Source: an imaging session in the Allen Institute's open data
# After the picture has gone: activity in the gaps in a patch of mouse visual cortex

Neurons in primary visual cortex are expected to respond while a picture is on the screen. In this patch of upper cortex, in a mouse long trained on the same eight photographs, most of the tuned signals came afterwards. Of twelve sites with a dependable response, three were active during the picture and nine during the blank grey that followed it. Their activity depended on which picture had just disappeared, and it still identified that picture above chance more than a second later.

That looks like the memory the animal needed, because its task was to compare each picture with the one before. Yet the signal did not measurably predict whether the mouse succeeded, and it largely vanished whenever the mouse stopped to drink. It may simply be an after-effect of seeing, whose strength is set by the animal's state. The evidence comes from three clear cell bodies and nine fainter signals in one dim recording, so it shows what such cells can do, and says little about how common they are.

## The circuit and the experiment

Excitatory neurons in layer 2/3 of primary visual cortex combine input from layer 4, from their neighbours and from other cortical areas, and pass the result to higher visual areas. Local inhibition keeps their firing sparse. Among the inhibitory cells are VIP interneurons, which mainly inhibit other interneurons and can thereby release excitatory cells from restraint. Familiar pictures evoke less activity in this layer than new ones (Garrett et al., 2020, eLife).

The mouse was a six-month-old female whose excitatory neurons carried the calcium indicator GCaMP6f. One plane, 175 micrometres deep, was imaged 31 times a second for 75 minutes. For an hour a photograph flashed for 0.25 s, followed by 0.5 s of grey, over and over. Licking when the photograph changed earned water. About 4% of flashes were omitted. Five minutes of grey came before and after the task, and ten showings of a 30 s film ended the session.

The mouse had met these pictures in 59 earlier sessions. For 40 minutes she ran most of the time and caught 114 of 184 changes (62%), licking on only 2 of 26 sham changes. Then she quit. In the last 20 minutes she mostly sat still and caught 1 of 108.

Of the 69 regions outlined as cells, only about ten look like cell bodies. Others look like dendrites, which could belong to deeper neurons, and many follow a faint brightness edge and probably contain no cell. I call them all "sites" and keep "cell" for visible cell bodies. "Activity" means fluorescence with the slow decay of the indicator discounted, as a percentage of resting brightness. A large constant background makes these percentages underestimates. A trace of screen light leaking into the microscope confirmed the stimulus timing to within one imaging frame. Most of it was subtracted along with the glow of the surrounding tissue.

## What the cells did

### 1. Each flash is followed by three phases of activity

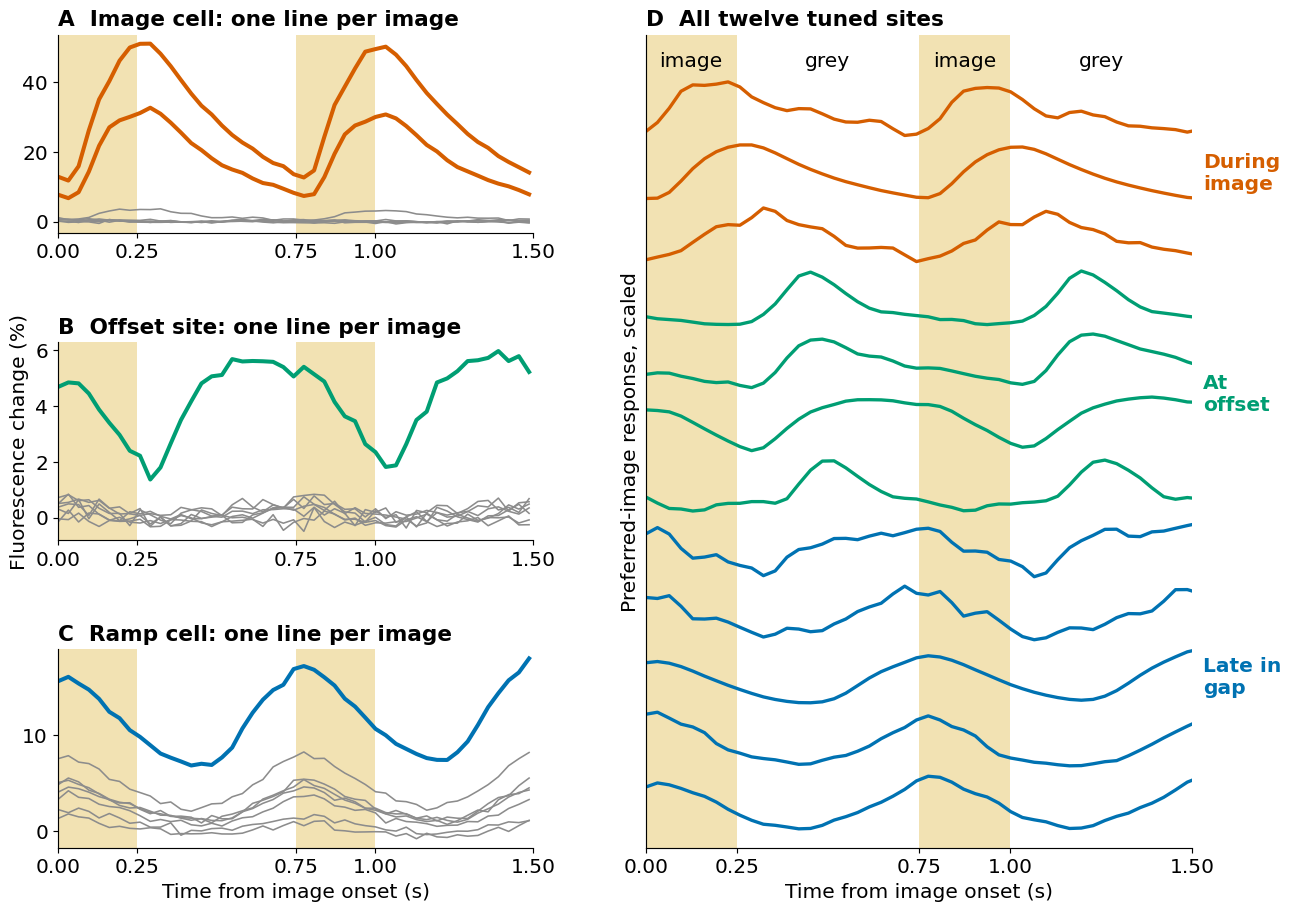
Twelve sites had a picture-dependent response that held up on trials set aside for testing. They divide the flash cycle between them (shading marks the picture, and coloured lines the preferred pictures).

Three responded during the picture, reaching half their rise 0.07 to 0.16 s after it appeared. One of these, the "image cell", gave the largest task response in the field. While the mouse worked, it produced a calcium transient on 96% and 87% of flashes of two pictures, on 11% of flashes of a third, and on about 1% for the other five.

Four responded to the picture's disappearance, reaching half their rise 0.12 to 0.17 s after it went off. They were narrowly tuned, each responding well to only one or two of the eight pictures.

Five were most active late in the gap. Four of these reached half their rise only 0.33 to 0.40 s after the picture had gone, and in all five fluorescence climbed until about the time the next picture arrived. The strongest, the "ramp cell", had an activity of 23% after its best picture and under 2% after its worst. A second ramp cell was only weakly tuned.

The gap responses are fresh rises, so lingering calcium cannot explain them. They were far larger in the strong sites than in the surrounding tissue. Both ramp cells and the strongest offset site kept their timing when the mouse sat motionless, although three weaker sites lost their response. A looser criterion admits 22 sites, of which 14 favour the gap.

There is a possible precedent. After a single brief grating, electrical recordings in this layer found a late, orientation-selective depolarisation, and more neurons fired late than early, 36 against 11 (Funayama et al., 2015, PLoS Biology). That study saw no clear late response to flashes longer than 0.2 s, however, so it may be a different phenomenon. Ramping before the picture was reported to be rare among excitatory cells in the present task (Garrett et al., 2020), so this patch may be unusual. The offset responses probably arise because a return to grey is itself a local change in brightness. My guess for the slow ramps is that each picture leaves a pattern of adaptation behind it, which favours certain cells once the inhibition evoked by the picture has faded.

### 2. The ramp cells stay active through a missing picture, without a sign of surprise

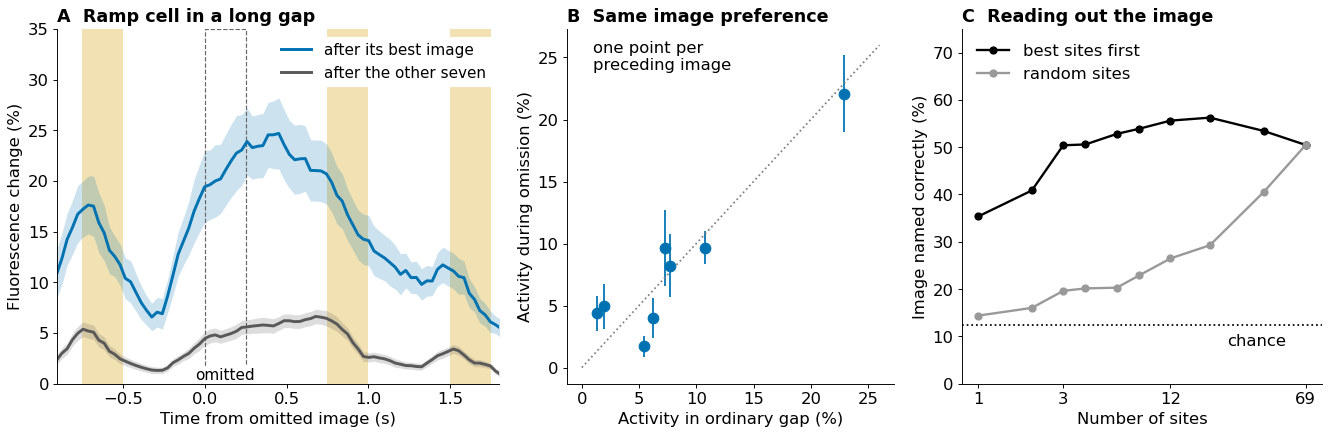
An omitted flash stretches the gap to 1.25 s. A cell signalling a broken prediction should jump when the picture fails to come. The ramp cells simply stayed active (panel A shows fluorescence, which lags behind activity). Over 189 omissions, the main ramp cell's activity levelled off, averaging 9.9% just before the picture was due and 8.1% through the extra grey. It dropped to 1.1% when a picture finally appeared. For the second ramp cell the figures were 2.6%, 3.3% and 0.1%. Neither changed significantly at the moment of omission.

The main ramp cell also kept its preference (panel B). Its activity during an omission was 22% after its best picture and 2 to 10% after the others. On the steady grey screen before the task, with the mouse running, it averaged about 3%. The best picture therefore pushed the cell well above its usual level on grey, for more than a second.

Electrical recordings in the same task likewise show no break at an omission, although visual cortical firing there keeps climbing (Nitzan and Buzsáki, 2025, Science Advances). VIP interneurons ramp between familiar pictures and are suppressed by their onset (Garrett et al., 2020). Disinhibition by those cells could give the ramp its timing, while a picture-specific input sets its height. No interneurons were recorded here, so that is a hypothesis.

### 3. Three sites carry most of the information about the picture

A readout of a single flash and its gap, tested on unseen trials while the mouse worked, named the picture 35% of the time from the image cell alone. Chance is 12.5%. Three sites gave 50%, and twelve gave 56% (panel C above). Adding the rest did not help. The best three were the image cell, the strongest offset site and the ramp cell, one from each phase. Twelve sites picked at random gave only 27%, twenty apparently empty sites 16%, and running, pupil, gaze and brain movement together 18%.

In the last quarter second of grey, the nine gap sites named the vanished picture 40% of the time. Some of that is leftover calcium. With the decay discounted they still reached 22%, while the three sites that respond during the picture fell to chance, at 13%. At the end of an omission, 1.0 to 1.25 s after any picture, the gap sites scored 25%, above every shuffled comparison, and about 20% with the decay discounted.

Coverage was uneven. The image cell's two pictures were recognised 90% and 82% of the time, and the other six 27 to 59%. This is what narrow tuning should produce in a small sample: each neuron reports its own pictures well and says little about the rest.

### 4. The lingering signal does not measurably predict the mouse's choice

If the mouse relied on this trace, she should have done better when it was clear. She caught 64% of changes when the gap sites had correctly identified the old picture, and 60% when they had not. The difference is well within chance, although 184 changes cannot exclude an advantage of up to about 20 percentage points.

The response to the new picture seemed at first to predict her choice, with a discrimination score of 0.66 on a scale where 0.5 is chance and 1 is perfect. But the image cell happened to prefer the two pictures she missed most often. She caught 21% and 41% of changes to those, against 43 to 88% for the others. Among changes to the same picture, the score was 0.50.

Adaptation offers another kind of memory. The image cell responded 1.6 times as strongly to a newly changed picture as to later repeats. An omission also let it recover, to 1.2 times its preceding response over all 31 cases, and 1.5 times in the ten that came late in a run of repeats while the mouse worked. The mouse behaved as though she used such a signal. She began licking on 33% of unchanged pictures that followed an omission, against 5% of ordinary repeats and 5% of the omissions themselves. A model that stores the last picture in depressed synapses produces this same error (Hu et al., 2021, PLoS Computational Biology).

Her errors fit adaptation, but these neurons do not decide between the two kinds of memory, since neither signal predicted her choice. Their responses during the picture were poor change detectors, scoring about 0.6, and a dozen sites could easily miss a link to choice that exists across the whole cortex.

### 5. Drinking halves the picture response and silences the main ramp cell

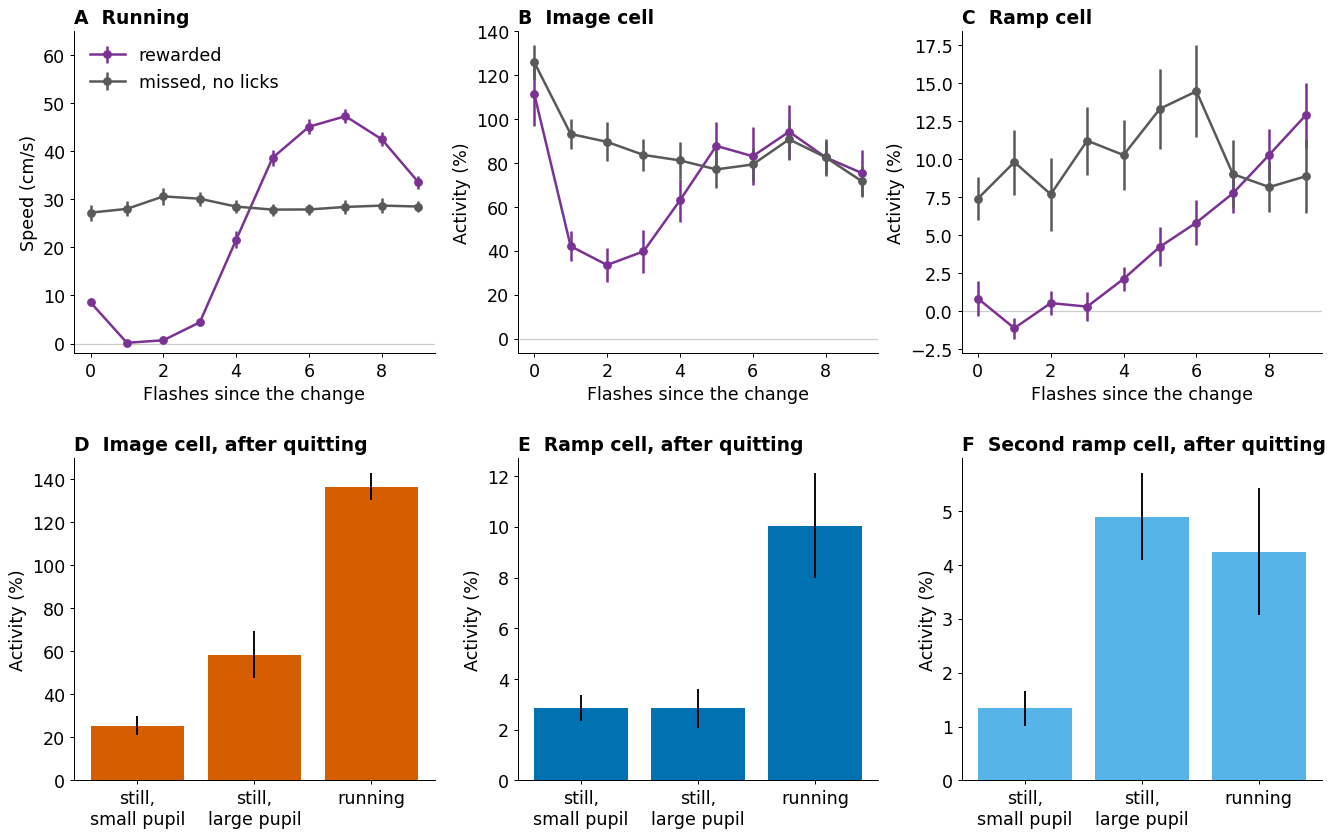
After each reward the mouse stopped for about three seconds to drink, while the pictures kept flashing. After a missed change she usually ran on (panel A). The cells thus saw the same sequence in two different states.

The image cell's response to the change itself was similar in both cases. Over the next three flashes it fell to 71% of that first response after 28 misses, and to 34% after 14 rewards (panel B). By the fifth flash the difference had gone. About half of what would pass for adaptation on rewarded trials was therefore tied to the drinking pause.

Most gap activity suffered more. The strongest offset site fell to about a fifth of its level after misses, though on only five rewarded trials. The main ramp cell fell from 9.6% activity to zero (panel C, for five pictures of intermediate effect). It recovered over five to six seconds, lagging well behind the return of running. The second ramp cell was spared, at 1.6% against 1.9%. Together, the gap sites named the vanished picture only 15% of the time during drinking, against 42% after misses.

Seen alone, the main ramp cell's slow climb would suggest growing anticipation of the next change. After misses, however, the cell was near full strength at once and did not grow over the next ten flashes. For these five pictures the climb is mostly recovery from the pause. Repetition may matter more for the cell's best picture: after 14 missed changes to it, most of them once the mouse had quit, activity grew from 10% to 18%. The twelve sites distinguished pausing from running with a score of 0.83, better than they detected changes.

The brain shifted by a few micrometres during drinking, but gaze and the resting brightness of quiet cells barely moved, which argues against an optical cause. The pupil narrowed by 7%. Unrewarded slowdowns also cut the main ramp cell's activity, to 38% of normal, but did not measurably affect the image cell. The ramp cell probably loses a drive linked to locomotion. For the image cell, stopping, licking and falling arousal cannot be separated.

### 6. Running and arousal act differently on different cells

After the mouse quit, she moved between sitting with a small pupil, sitting with a large pupil, and short runs. The three tuned cell bodies treated these states differently (panels D to F above).

The image cell's response was 2.3 times larger with a large pupil than with a small one, and 5.4 times larger during running, when the pupil was larger still. The main ramp cell was indifferent to the pupil while the mouse sat, but was 3.5 times more active when she ran. The second ramp cell did the reverse. It was 3.6 times more active with a large pupil, and running added nothing.

So two cells with nearly the same timing followed different aspects of state, which a single gain applied to the whole patch cannot explain. Different mixtures of neuromodulatory and movement-related input are a plausible cause. The focus drifted slowly during the session, but the pupil effects and the running effects survived allowance for elapsed time. Overall, picture readout from the twelve sites fell from 56% while the mouse worked to 38% after she quit, a comparison to which the drift could contribute.

### 7. Two cells produce most of the visible events, and others wait for one moment

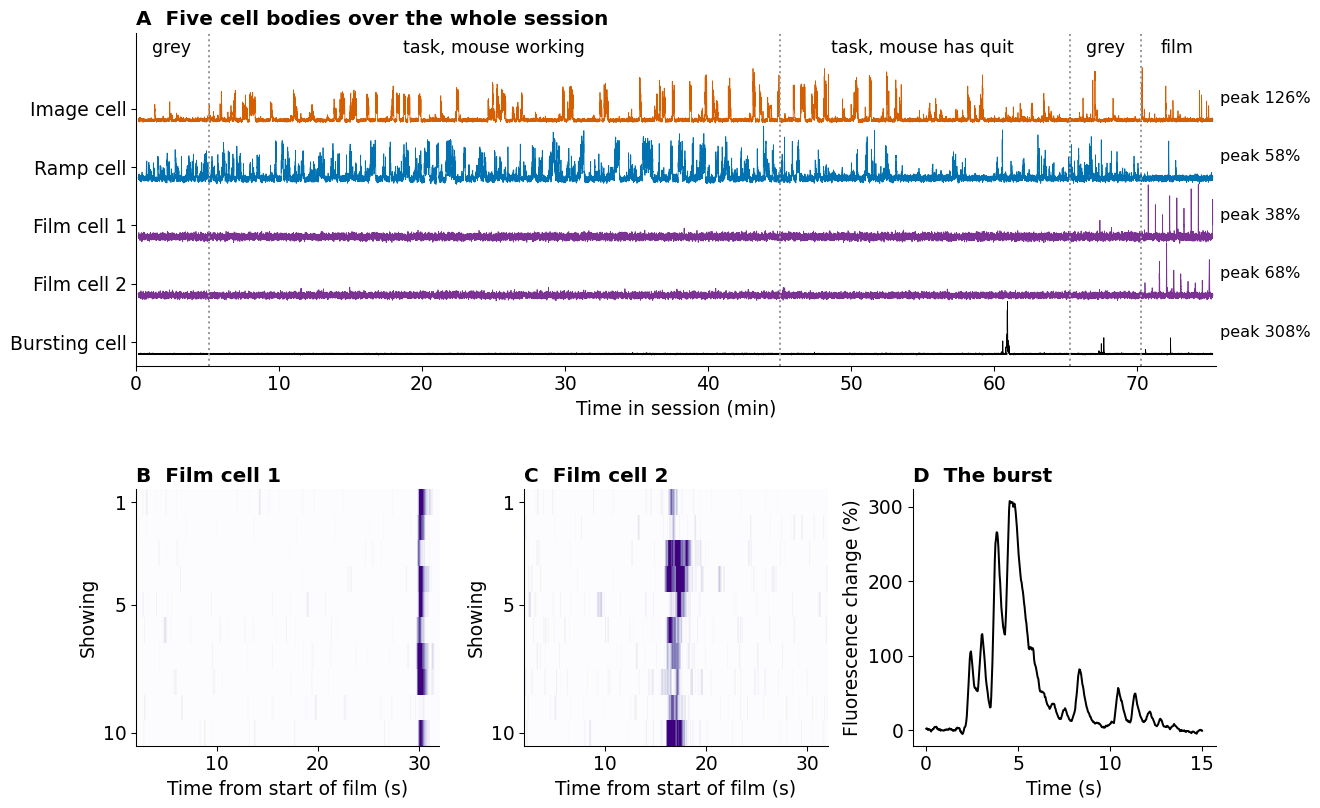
The field produced 3,162 clear calcium transients, and the image cell and main ramp cell supplied 63% of them, partly because so few cells were clearly in view. Only 21 sites had ten or more, and the typical one among these had about one every three minutes. In 57% of flash cycles no site had a transient, and no cycle involved more than four. The median transient was a 20% rise in fluorescence, and one in a hundred exceeded about 100%.

Thirty-one sites had no transient at all, but they should not be counted as silent neurons, since many are probably not neurons. Imaging of this kind also often detects fewer than 10% of isolated spikes (Huang et al., 2021, eLife), so the events counted here are probably bursts.

Real cells could still be almost completely quiet. One had no transient during the entire hour of photographs, then fired at the closing moment of the film on nine of ten showings, with its peak varying by only about 0.07 s (panel B). Another had four small transients in that hour, then responded about 17 s into the film on all ten showings (panel C). Their silence during the task most likely reflects selectivity: eight photographs did not contain what they respond to. The pupil was also much wider during the film, however, and drift may have brought the first cell into better focus.

Five of the 21 active sites were tied to neither the photographs nor the film. One of them, a bright cell body, gave a single small transient in the first 60 minutes of the session. It then produced the largest event of the recording, a burst lasting about ten seconds and peaking at 308% (panel D). That burst held about four-fifths of its signal for the whole session. The mouse was still, and her gaze was at an extreme of its range. The cell later fired on plain grey with her gaze at the same extreme, so it may respond to eye position or to the edge of the screen. Earlier glances that way drew nothing, and the cause is unknown.

## What this patch suggests

In this mouse, a familiar picture set off a sequence lasting several times longer than the picture itself: a few sites responded to its arrival, others to its removal, and others came on late and stayed active until the next picture cut them off. Each phase said something about which picture it had been. How strongly the cells responded depended on whether the animal was running, drinking or sitting quietly, by factors of two to five or more.

The recording cannot say whether the late activity is generated in cortex or inherited from an afterimage in the retina or thalamus. Nor can it say whether training created it, since no unfamiliar photographs were shown. It does show that information about a recent stimulus can persist in visual cortex, at just the time a task calls for it. Whether the animal uses that information remains open.

